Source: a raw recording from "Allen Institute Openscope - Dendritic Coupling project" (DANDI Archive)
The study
The authors image two depths of visual cortex at once in awake, head-fixed mice, free to run on a wheel, to ask whether coupling between apical dendrites and cell bodies of pyramidal neurons depends on how well visual input matches predictions. Mice were habituated to Gabor-patch sequences and natural movies, whose patterns were violated in later sessions.

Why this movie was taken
It is one excerpt of many recordings, not chosen for what it shows, and may be uneventful. Female mouse 621603 (Rbp4-Cre;Camk2a-tTA;Ai93, 171 days), anteromedial visual area; GCaMP6f in layer 5 pyramidal neurons brightens when calcium rises with activity. Left: nominal 20 µm, aimed at apical dendrites; right: nominal 300 µm, aimed at cell bodies. Bright cells can ghost at the same spot in the other panel. Sequences run throughout ('fixed' block: four 0.3 s Gabor images, then 0.3 s blank, every 1.5 s); pattern-violating ones at 7.9-10.6 and 31.9-34.6 s. Recorded running speed is 0 cm/s throughout. 160 frames, 0-44.41 s, about 0.28 s each (three 10.7 Hz raw frames averaged), so single images are barely resolved. Motion-corrected and denoised by the authors; each panel has its own fixed contrast (left range much narrower), gamma 0.7. Scale not recorded; orientation may be rotated or mirrored.

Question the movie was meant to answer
Does activity in each plane change over time, is any change related to regular or pattern-violating sequences, and do the two planes change together or separately?

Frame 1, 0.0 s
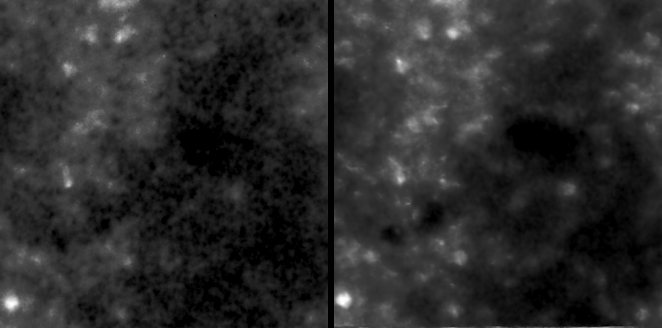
Layer 5 pyramidal neurons in the anteromedial visual area span most of the cortical depth: cell bodies and basal dendrites lie deep, and an apical trunk climbs to a tuft near the surface. In other work, feedforward input reaches largely the basal and perisomatic region, while feedback from higher areas reaches the tuft. Tuft calcium spikes can drive bursts at the soma, and somatic spikes can travel back up the trunk, so the two compartments may act together or apart. The experiment asks whether pattern-violating images change that relationship. GCaMP6f reports calcium entering with spikes, decaying over a few hundred milliseconds, so separate images will blur together.

In this first frame the deep plane holds scattered compact bright patches, probably cell bodies and thick dendrites with high resting or recent calcium, among hazier neuropil. The large dark oval and smaller dark gaps are probably blood vessels or their shadows. The superficial plane is dimmer, and no continuous tuft branches can be traced. Its brightest spots and broad dark region nearly match those of the deep plane, so much of this pattern is probably ghosting rather than apical activity. The mouse is stationary, and one frame cannot separate ongoing firing from baseline fluorescence.

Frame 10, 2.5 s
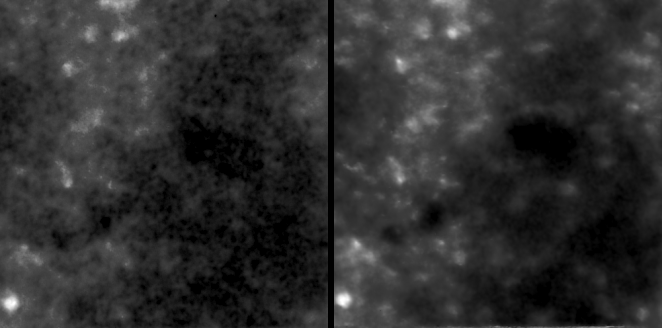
A deep-plane dendrite fires a brief calcium event early in the interval. A short, irregular process near the edge of the field is already brightening at 0.3 s, peaks at 0.6 s, is clearly dimmer at 0.8 s and is nearly back to its faint baseline by 1.7 s, a fast rise and decay that fits GCaMP6f after a few spikes or a short burst. Its elongated shape suggests a dendritic segment rather than a round cell body, though the movie cannot show whether calcium entered with back-propagating spikes or a local dendritic spike. A smaller spot farther along the same field edge follows about one frame later, peaking at 0.8 s, so the two need not belong to one cell.

By 2.5 s a separate deep patch has brightened, while an isolated spot beneath the large vessel has faded since about 1.1 s. Neurons are therefore active sparsely and at different times. The superficial plane brightens at the dendrite's position, so ghosting explains this better than coupled tuft activity. Only regular sequences are running, and one event cannot be tied to an image.

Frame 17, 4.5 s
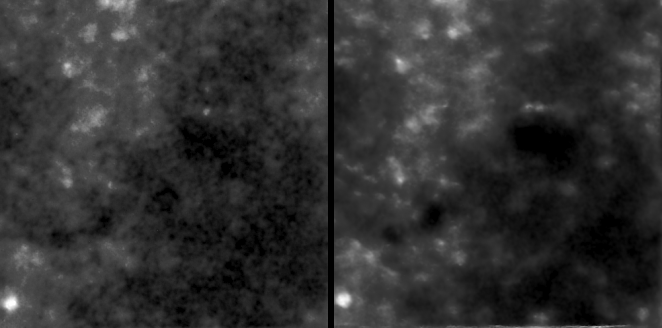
Several deep-plane processes fire one after another rather than together, which supports sparse, asynchronous activity. The patch that was brightening at 2.5 s, near the persistently bright cell, peaks at 2.8 s. A patch beside the smaller vessel brightens at 3.1 s and is fading by 3.4 s. A long oblique process reaching from the first patch, probably a dendrite, then lights up along its length at 3.4 s and has largely dimmed by 3.9 s. The whole visible stretch rises within one frame, so calcium probably entered along it nearly at once, as back-propagating spikes or a regenerative dendritic event would allow. A small spot nearby is bright at 3.4-3.9 s and gone by 4.2 s.

At 4.5 s a short row of spots brightens at the rim of the large vessel, perhaps beads of one dendrite. The superficial plane gains a single compact spot at nearly the same place, and earlier a faint copy of the oblique process. Ghosting remains the simplest explanation, so neither shows tuft-soma coupling. Only regular sequences have run, and these staggered events show no common response.

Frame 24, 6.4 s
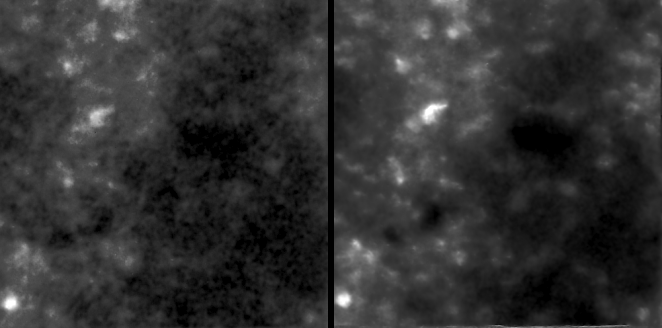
A deep-plane neuron starts a strong calcium event near the end of this interval, after about a second of near quiet. A wedge-shaped patch with a tapering process, perhaps a cell body with the base of a dendrite, brightens at 6.1 s and further at 6.4 s, while the rounder patch beside it hardly changes. This stepwise climb suggests repeated spikes or a burst. The patch near the persistently bright cell, active at 2.8 s, fires again at 6.1 s and is already weaker at 6.4 s. The beaded process at the large vessel fades by 5.6 s.

The superficial plane brightens in the same wedge shape, which favours ghosting. It creeps up slightly from about 4 s, well before the deep rise, but the authors' denoising probably spreads an event over neighbouring frames in this dim plane, so the small lead is no sign of tuft activity driving the cell. The earlier superficial spot is gone at 4.7 s while the deep beads remain bright, which weakens my ghosting explanation there; a brief local event or noise is possible. Only regular sequences have run, so this rise cannot reflect a violation.

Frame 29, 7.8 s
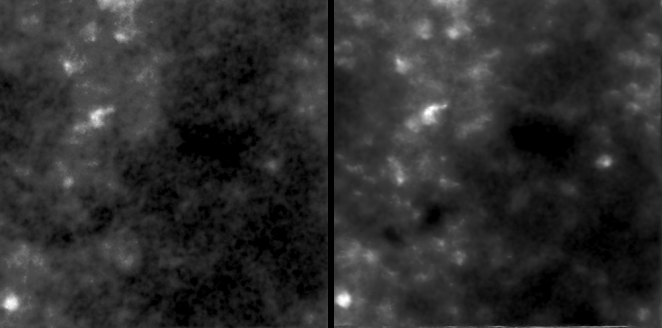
Two deep-plane neurons are active in this interval, on separate time courses. The wedge-shaped cell's calcium falls by 6.7 s and stays lower through 7.3 s, then climbs again at 7.5 s before easing slightly at 7.8 s. This neuron probably fired a second group of spikes, rather than one long burst. Its two bright phases are about 1.1 s apart, which does not obviously match the 1.5 s sequence cycle, though two events are too few to rule out visual drive.

A compact, rounded patch beyond the large vessel, perhaps a cell body or a thick dendrite in cross-section, brightens slightly at 7.0 s, strongly at 7.3-7.5 s, and is dimming by 7.8 s, as expected for a short burst.

The superficial plane brightens at both matching positions with nearly the same timing and shape, so ghosting again explains it better than tuft activity. Both rises precede the first pattern violation at 7.9 s, so neither can be a response to it.

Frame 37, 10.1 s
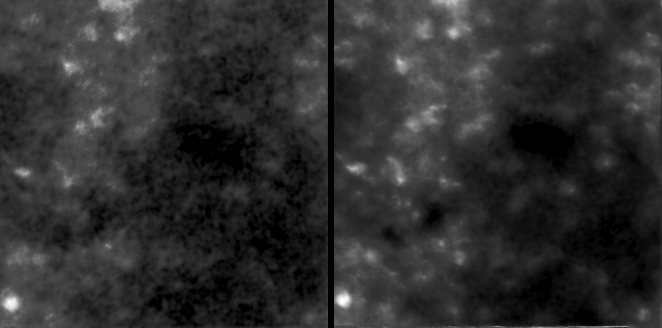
The deep plane quiets as the first pattern violation begins, then two structures brighten together late in the violation period. The wedge-shaped cell is clearly dimmer by 8.1 s and has mostly settled by 8.9 s. The rounded patch beyond the large vessel falls steeply to a faint level by 8.7 s. Both decays fit GCaMP6f clearing calcium after bursts that began before the violation, so the drop need not mean suppression. The patch near the persistently bright cell gives only a small rise at 8.4 s.

At 9.5 s, about 1.6 s into the violation, a short process near the field edge and a structure cut off by another edge brighten in the same frame. The process peaks at 9.8 s and is fading at 10.1 s, probably after a few spikes or a brief dendritic event. It is probably the same process that flared at 0.6 s under regular sequences, so its firing does not need a violation. The pairing could reflect shared drive or chance, and most other structures stay steady.

The superficial plane brightens and fades where the process lies, again most simply a ghost, so it gives no evidence of tuft-soma coupling.

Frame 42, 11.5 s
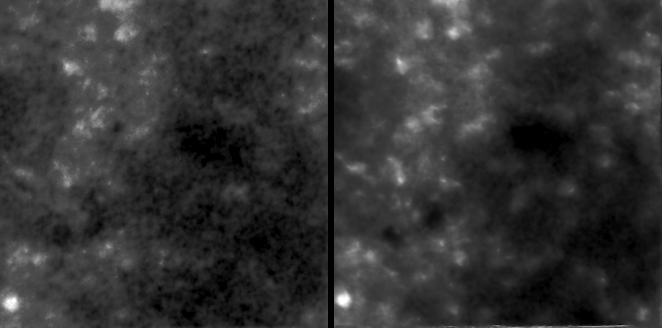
The process that fired late in the violation period falls to a low level by 10.6 s, much of the fast decay expected of GCaMP6f after a brief event, and a faint glow remains. Its superficial copy fades alongside it, as a ghost would. No deep-plane neuron starts a clear calcium event through 11.5 s, so the end of the violation and the return to regular sequences bring no visible common response from single cells.

From about 10.9 s a diffuse change appears instead. The hazy fluorescence between deep cells climbs, the smaller deep vessel loses contrast and the large vessel's shadow shrinks, while superficial fine spots become clearer beside a small dark gap. The compact deep structures keep their pattern, so the tissue has not moved far. Weak calcium rises spread through dendrites and axons of the neuropil could brighten the haze; a narrowing vessel, or a slight depth shift even though the wheel is still, could also do it. The superficial spots may be fine processes or ghosts, and their shared timing with the deep haze is not evidence of tuft-soma coupling.

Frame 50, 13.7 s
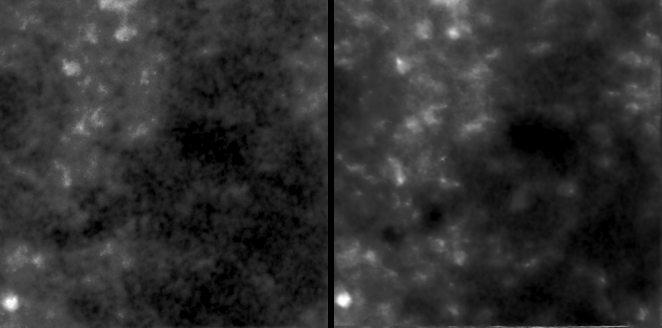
Deep-plane neurons resume sparse, staggered firing now that regular sequences are running again. The patch near the persistently bright cell, active at 2.8 and 6.1 s, flares again at 11.7 s and has mostly decayed by 12.3 s. A small spot across the field, perhaps a dendrite in cross-section, is brightest at 12.3 s and fading by 12.8 s; the edge structure that was active at 9.5 s also brightens at 12.3 s. A compact patch beside the central cluster brightens at 12.6-12.8 s and is gone by 13.4 s, and a spot at the lower rim follows at 12.8 s. Each event probably reflects a few spikes or a short burst. Their spread over about a second argues against a shared response to one image or a rebound after the violation. That the edge structure repeats here also weakens any link between its 9.5 s event and the violation.

The rim spot has a faint superficial copy, most simply a ghost; the two spots before it have no clear counterpart there. The deep haze falls back, the smaller vessel regains contrast and superficial fine spots soften, so these background changes rise and fall together and need not mean a loss of apical activity.

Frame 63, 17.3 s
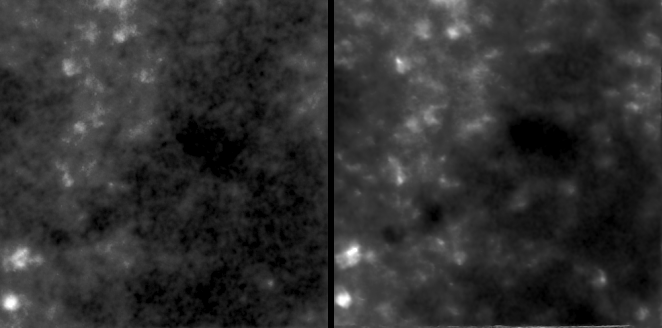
Deep-plane activity stays sparse and staggered, and the edge patch near the persistently bright cell fires twice more. It brightens at 14.8 s, is back to baseline by 15.6 s, then climbs slightly at 16.8 s and strongly at 17.3 s, while the rounder spot beside it barely changes. Its brightest part differs between the two events, so the patch probably contains overlapping processes or cells. The events are about 2.5 s apart, which does not obviously fit the 1.5 s sequence cycle.

Between them, a small spot at the near tip of the large vessel flares at 15.4 s. A wedge-shaped structure below that vessel, at one end of a hazy arc, then starts to rise at 15.6 s, peaks at 16.2 s and is fading by 16.8 s. It lies well apart from the cell that burst at 6-7.5 s, so it is a different neuron or dendrite. A small curved process near the lower rim brightens at 17.3 s.

The superficial plane mirrors the edge patch and the rim process, most simply as ghosts; the 16.2 s event has no clear copy. Its large vessel shadow sharpens slightly, without a deep event to match.

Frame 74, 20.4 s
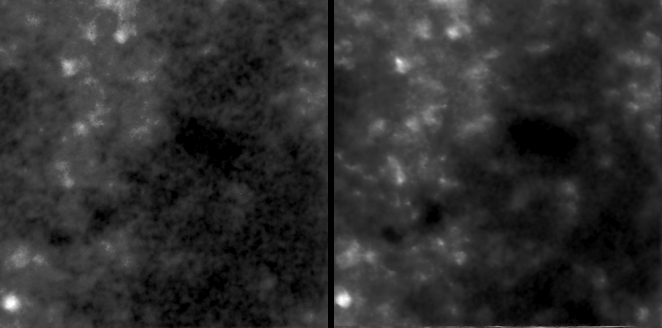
Two deep-plane structures that were active at 17.3 s finish their calcium events here, and the firing then moves to other neurons. The edge patch peaks at 17.6 s, is clearly weaker at 18.4 s and has mostly settled by 19.0 s. The curved rim process peaks at the same time and fades over the same second. Their overlapping time courses could reflect shared input or chance, since one coincidence cannot separate the two.

A small spot below the large vessel, probably a dendrite in cross-section, is bright at 18.2-18.4 s and gone by 19.0 s, which suggests a few spikes. The far limb of the hazy arc below the same vessel then brightens at 19.8-20.1 s and is easing at 20.4 s, when a hazy patch near the opposite field edge, the one active at 12.8 s, brightens. Only regular sequences are running, and these later events show no common timing.

The superficial plane follows the edge patch and rim process, again most simply as ghosts. The 18.2-18.4 s and 20.1 s deep events have no clear superficial counterpart, but events this weak would leave little ghost, so their absence says nothing about tuft-soma coupling.

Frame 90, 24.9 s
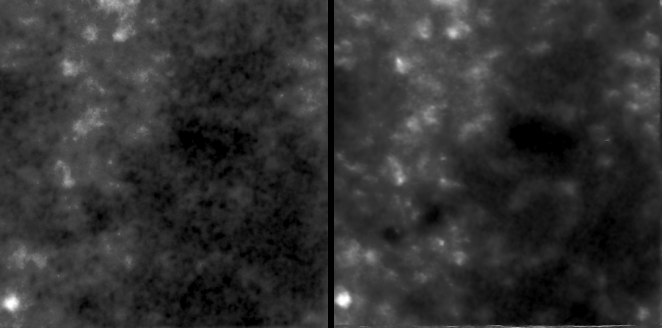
The deep plane falls nearly quiet with only regular sequences running, apart from one brief calcium event. The hazy patch that brightened at 20.4 s and the far limb of the arc below the large vessel are both back to baseline by about 21.2 s. One of the cells that is bright at rest, raised modestly since 19.8 s, eases after 21.8 s.

A small spot within the edge patch near the persistently bright cell then flares at 21.8 s and is gone by 22.6 s, probably a few spikes or a local dendritic event. Its neighbour brightens little, which supports the idea that this patch contains several overlapping processes. The superficial plane shows no clear copy, so this event offers no sign of tuft-soma coupling.

The superficial plane instead changes slowly: from about 23.5 s its fine spots and a hooked process become slightly clearer and its vessel shadows change outline, as the deep haze rises a little and the smaller deep vessel loses some contrast. This resembles the change at 10.9 s. Diffuse neuropil calcium, vessel width or a slight depth change could each cause it.

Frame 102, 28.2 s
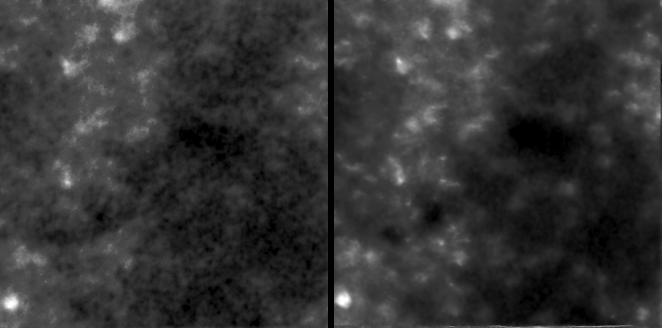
The edge patch near the persistently bright cell fires again, while most other deep-plane neurons stay quiet under regular sequences. Its upper part brightens at 26.0 s, stays bright through 26.5 s and is back near baseline by 27.1 s, which fits a short burst. The rounder spot beside it changes little, further support for several overlapping processes. The patch's events recur at irregular intervals of roughly 2.5-4.5 s, so they show no clear lock to the 1.5 s sequence cycle.

A short process in the lower field, probably a dendritic segment, flares at 27.4-27.7 s and is almost gone by 28.2 s; a tiny spot at the field edge brightens at 27.7 s, perhaps by chance. The process has a brief superficial copy at 27.7 s, most simply a ghost.

The superficial plane otherwise changes gradually: its hooked process becomes a more compact streak and the large vessel shadow softens. Meanwhile, a hazy deep arc below the large vessel fades slowly. Slow depth drift could explain these changes, although the arc could also be losing calcium.

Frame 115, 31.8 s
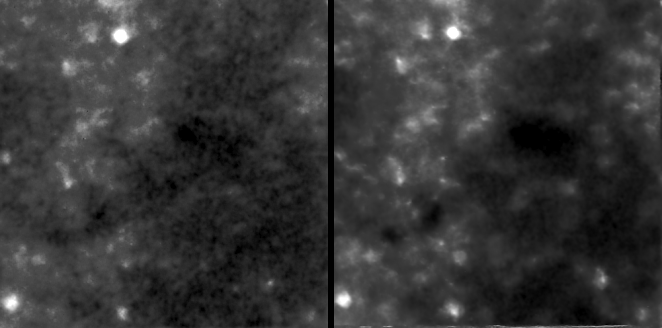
A deep-plane neuron starts the strongest calcium event so far. A round structure with short processes leaving it, probably a cell body with its first dendrites, is far brighter by 30.7 s and peaks at 31.0 s, when the processes light up too. Its centre stays at the display ceiling, which hides the decay, but its flanks have lost more than half the rise by 31.8 s; this fits one short, strong burst. The matching superficial spot starts to brighten near 28.5 s, over two seconds earlier. The authors' denoising probably spreads strong events over nearby frames in this dim plane, so the early rise cannot be taken as the dendrite leading the soma.

Other neurons join in. A small spot above the smaller vessel flares at 29.0 s. Near the burst, a short process beside the large vessel brightens at 31.3-31.6 s, a lower-rim spot rises steeply to a strong peak at 31.6 s, and the curved lower-field process rises at 31.6-31.8 s. The last two have superficial copies. A field-edge spot appears in the superficial plane at 31.8 s as its deep counterpart begins to rise, in the proportion expected of a ghost. These events begin before the violation at 31.9 s, so they cannot be responses to it.

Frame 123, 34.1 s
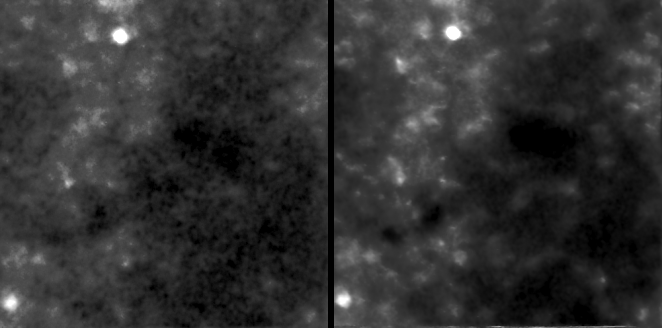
The round deep cell fires again about 0.8 s into the second pattern violation, after most earlier events have faded. Its flanks, which had dimmed by 32.4 s, climb again at 32.7 s and peak at 33.0-33.2 s, with the processes leaving it lighting up a second time; they are falling by 33.5 s. This is a second burst about two seconds after the first. A compact patch near the opposite side of the field brightens in the same frame, at 32.7-33.0 s, and is gone by 33.8 s. This overlap could reflect shared drive, and the first violation also brought two structures up together, at 9.5 s. However, the round cell was already bursting before the violation, so chance remains plausible.

The violation period is busy elsewhere too. A field-edge spot peaks at 32.1 s with its superficial copy, a rounded patch beside the round cell flares at 32.1-32.4 s, and the edge patch near the persistently bright cell rises at 32.4 s. The flurry began before the violation, so it is not a clear response. The lower-rim and lower-field events largely decay by 32.7 s, as expected after short bursts. The superficial plane copies the round cell's burst, leaving no clear independent tuft response.

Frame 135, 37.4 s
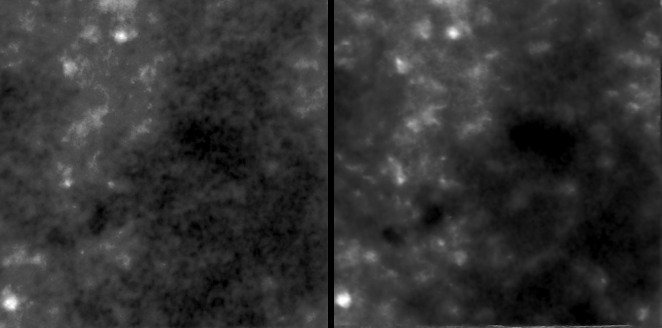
The round deep cell clears calcium from its second burst as the second violation ends. Its flanks have lost half their rise by about 34 s and most of it by 35.5 s, while the core, held at the display ceiling until about 35 s, is smaller by 35.8 s and only moderately bright at 37.4 s. A core signal this long is unusual for GCaMP6f after a few spikes, so a large calcium load or continued sparse spiking probably prolongs it. The superficial counterpart outlasts the deep flanks by one to two seconds. Denoising probably stretches this dim ghost, so it need not be lingering tuft calcium.

Other deep neurons stay nearly quiet as regular sequences return. The edge patch near the persistently bright cell and another edge spot brighten modestly at 35.8 s, and a small spot beyond the large vessel flares only at 36.3 s, without a clear superficial copy.

From about 36.3 s, some superficial processes stand out more while the dark regions of that plane slowly fill in. Deep structures change little, so this could be slow tissue movement or weak diffuse signal, and nothing ties it to the violation.

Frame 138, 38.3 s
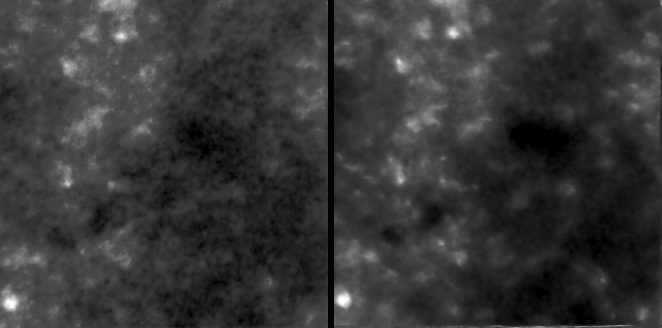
Layer 5 neurons stay nearly quiet under regular sequences: no deep cell body or dendrite starts a clear calcium event, and the brightest structures hold almost steady through 38.3 s. This is a lull of about a second like earlier ones, so it gives no sign of a delayed response to the second violation.

The background does change. The haze between deep cells brightens, the large deep vessel becomes flatter along its lower edge, and the smaller one loses some contrast. In the superficial plane, the thin curved process visible through 37.7 s loses its outline by 38.0 s, while other small patches change texture and a faint spot emerges in the lower field. The same pairing of brighter haze and weaker vessel shadows appeared near 11.5 s. Weak calcium rises across the neuropil, a narrower vessel or a slight depth shift could each produce it, and the movie cannot choose between them. Neither plane shows evidence of tuft-soma coupling here.

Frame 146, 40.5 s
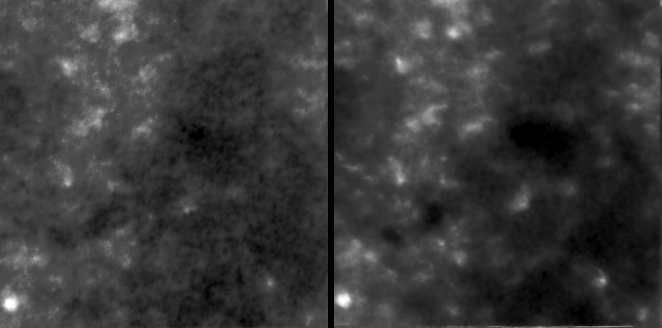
Deep layer 5 neurons end their lull with staggered calcium events under regular sequences. The small curved process near the lower rim, active at 17.6 s, is bright by 39.1 s, peaks again at 39.9 s and is weaker at 40.5 s, so repeated spikes probably sustain it. A short process beside the large vessel flares at 39.4 s and is near baseline by 40.2 s, as a brief spike group would produce. The wedge-shaped cell that burst at 6-7.5 s fires again at 39.9 s, at a little over half its earlier size, and is fading by 40.5 s. The structure below the large vessel that fired at 16.2 s brightens at 40.5 s. This spread over more than a second shows no common response to one image, and the return of the same cells shows that their long silences were not loss of the cells or of focus.

The superficial plane copies the rim event and, at 40.5 s, the structure below the vessel, most simply as ghosts; it changes only weakly with the vessel-side flare and the wedge-shaped cell. Elsewhere its small vessel shadows lose contrast as the plane slowly brightens, which could be drift in depth as easily as tuft activity.

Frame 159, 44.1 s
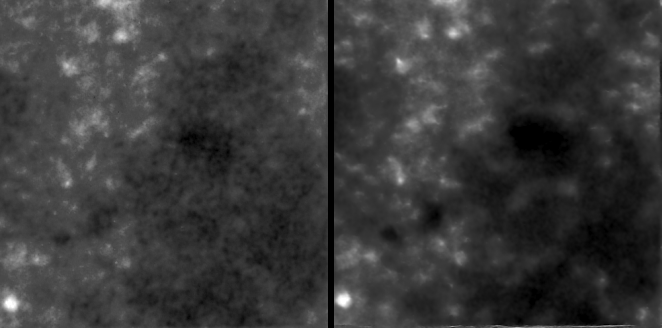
Deep layer 5 neurons finish their staggered events, then fall quiet under regular sequences. The patch below the large vessel is back to its faint arc by 41.1 s, as a brief spike group would allow, while the lower-rim process fades more slowly, reaching near baseline by about 42.5 s. Part of the edge patch near the persistently bright cell flares at 40.8-41.1 s and is much weaker at 41.6 s, just as a structure at another field edge, active earlier at 9.5 and 12.3 s, brightens; that one has dimmed by 42.5 s. A different part of the edge patch flares alone at 42.2 s, which again suggests overlapping processes. These handovers suggest sparse firing rather than a shared response.

The superficial plane copies the 41.6 s event and the rim decay, most simply as ghosts. By 44.1 s its short oblique processes and fine spots sharpen while the deep haze rises and deep cells stay steady. Its dark regions have also filled in over many seconds. Depth drift, diffuse neuropil calcium or weak apical activity could each contribute. Across the movie, neither violation produced a clear common response, and ghosting leaves tuft-soma coupling unresolved.

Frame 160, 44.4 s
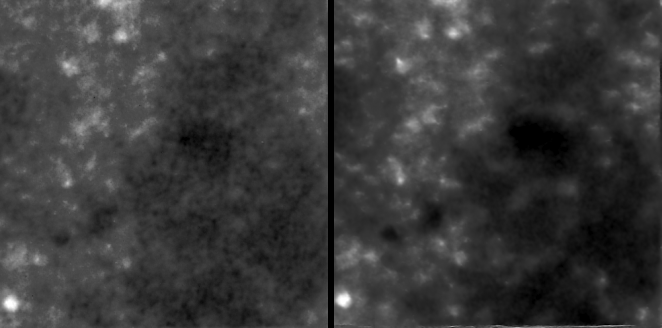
Layer 5 neurons stay quiet as the recording ends under regular sequences. No deep cell body or dendrite starts a clear calcium event, and the persistently bright cell and its neighbouring patches hold steady. The faint arc below the large vessel dims slightly, which is too small a change over one frame to call a fall in calcium.

In the superficial plane, the short oblique process beside the large vessel's shadow persists, while a fainter thin streak near the smaller vessel's shadow is lost and fine texture changes around it. The streak is lost without a matching deep event, so a slight depth shift or residual noise is likelier than a dendrite switching off, although a brief local signal cannot be excluded. This last interval adds no evidence for tuft-soma coupling or for a delayed violation response.

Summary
Layer 5 pyramidal neurons receive input on deep basal dendrites and on an apical tuft near the surface. In mouse primary visual cortex, nearly all tuft calcium events also appear at the soma, while around 40% of somatic events fade before the tuft (PMC6974354). GCaMP6f shows the calcium from this activity.

In this stationary mouse, deep cell bodies or processes fired sparsely and mostly at different times. A dendrite flared at 0.6 s and again at 9.5-9.8 s. A wedge-shaped cell probably fired two groups of spikes, at 6.1-6.4 s and 7.5 s, and another at 39.9 s. The edge patch was active repeatedly from 2.5 to 42.2 s, with its parts often brightening separately. The strongest events came from a round structure, probably a cell body, which burst from 30.7 s and again from 32.7 s and was still fading at 37.4 s. Quiet spells came between events and at the end.

Superficial events copied deep ones in place, usually at about a twentieth of their size, as ghosts would. Diffuse deep fluorescence also rose and fell slowly as vessel shadows weakened and strengthened.

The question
The movie answers this partly. Deep activity clearly changes over time, as at 3.4, 6.4, 17.6 and 31.0 s. No consistent link to the sequences is visible: about 1.7 deep events began per second in both regular and violation periods, with no preferred point in the 1.5 s cycle. Two structures brightened together in each violation (9.5 and 32.7 s), but both structures of the first pair also fired under regular sequences, and the round cell of the second pair had burst before that violation. The busiest spell began before the second violation. Two violations and 0.28 s frames cannot exclude weak responses.

The planes often change together, but ghosting explains this most simply. Every strong, compact, brief superficial event had a deep match. Some weaker or briefer deep events lacked a clear superficial copy (16.2, 18.4, 21.8 s), but denoising can hide brief faint ghosts, so this is not good evidence of separation. The superficial plane also brightened gradually, without a lasting deep rise, for reasons the movie cannot show. Dendrite-soma coupling remains unresolved.

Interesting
1. The round cell burst twice about two seconds apart, and its core stayed bright for over six seconds (30.7-37.4 s). Its superficial spot seemed to start two seconds early and end late. Denoising probably explains that, because smaller versions of the same spread flank strong events elsewhere. The two bursts are clear; the long core signal may be a large calcium load or continued spiking. Raw, undenoised frames or electrical recording would separate these and test whether the tuft ever leads.

2. Diffuse deep fluorescence rose near 11.7, 31.8, 38.5 and 44.4 s, as vessel shadows weakened and, near 11.7 and 44.1 s, superficial fine processes sharpened. Weak calcium across the neuropil, changing vessel width or small depth shifts could do this. The link is clear; the cause is not. A calcium-independent red label, vessel-diameter measurements and body video would test it, since calcium should change GCaMP6f alone.

3. One cell near the field edge stayed bright throughout (0.0-44.4 s). Its centre reaches the display ceiling, but its unsaturated rim was also nearly steady. It may have high resting calcium, heavy indicator expression or poor health. The persistence is clear; the cause is a guess. A red expression marker and later imaging for nuclear filling would help distinguish these.

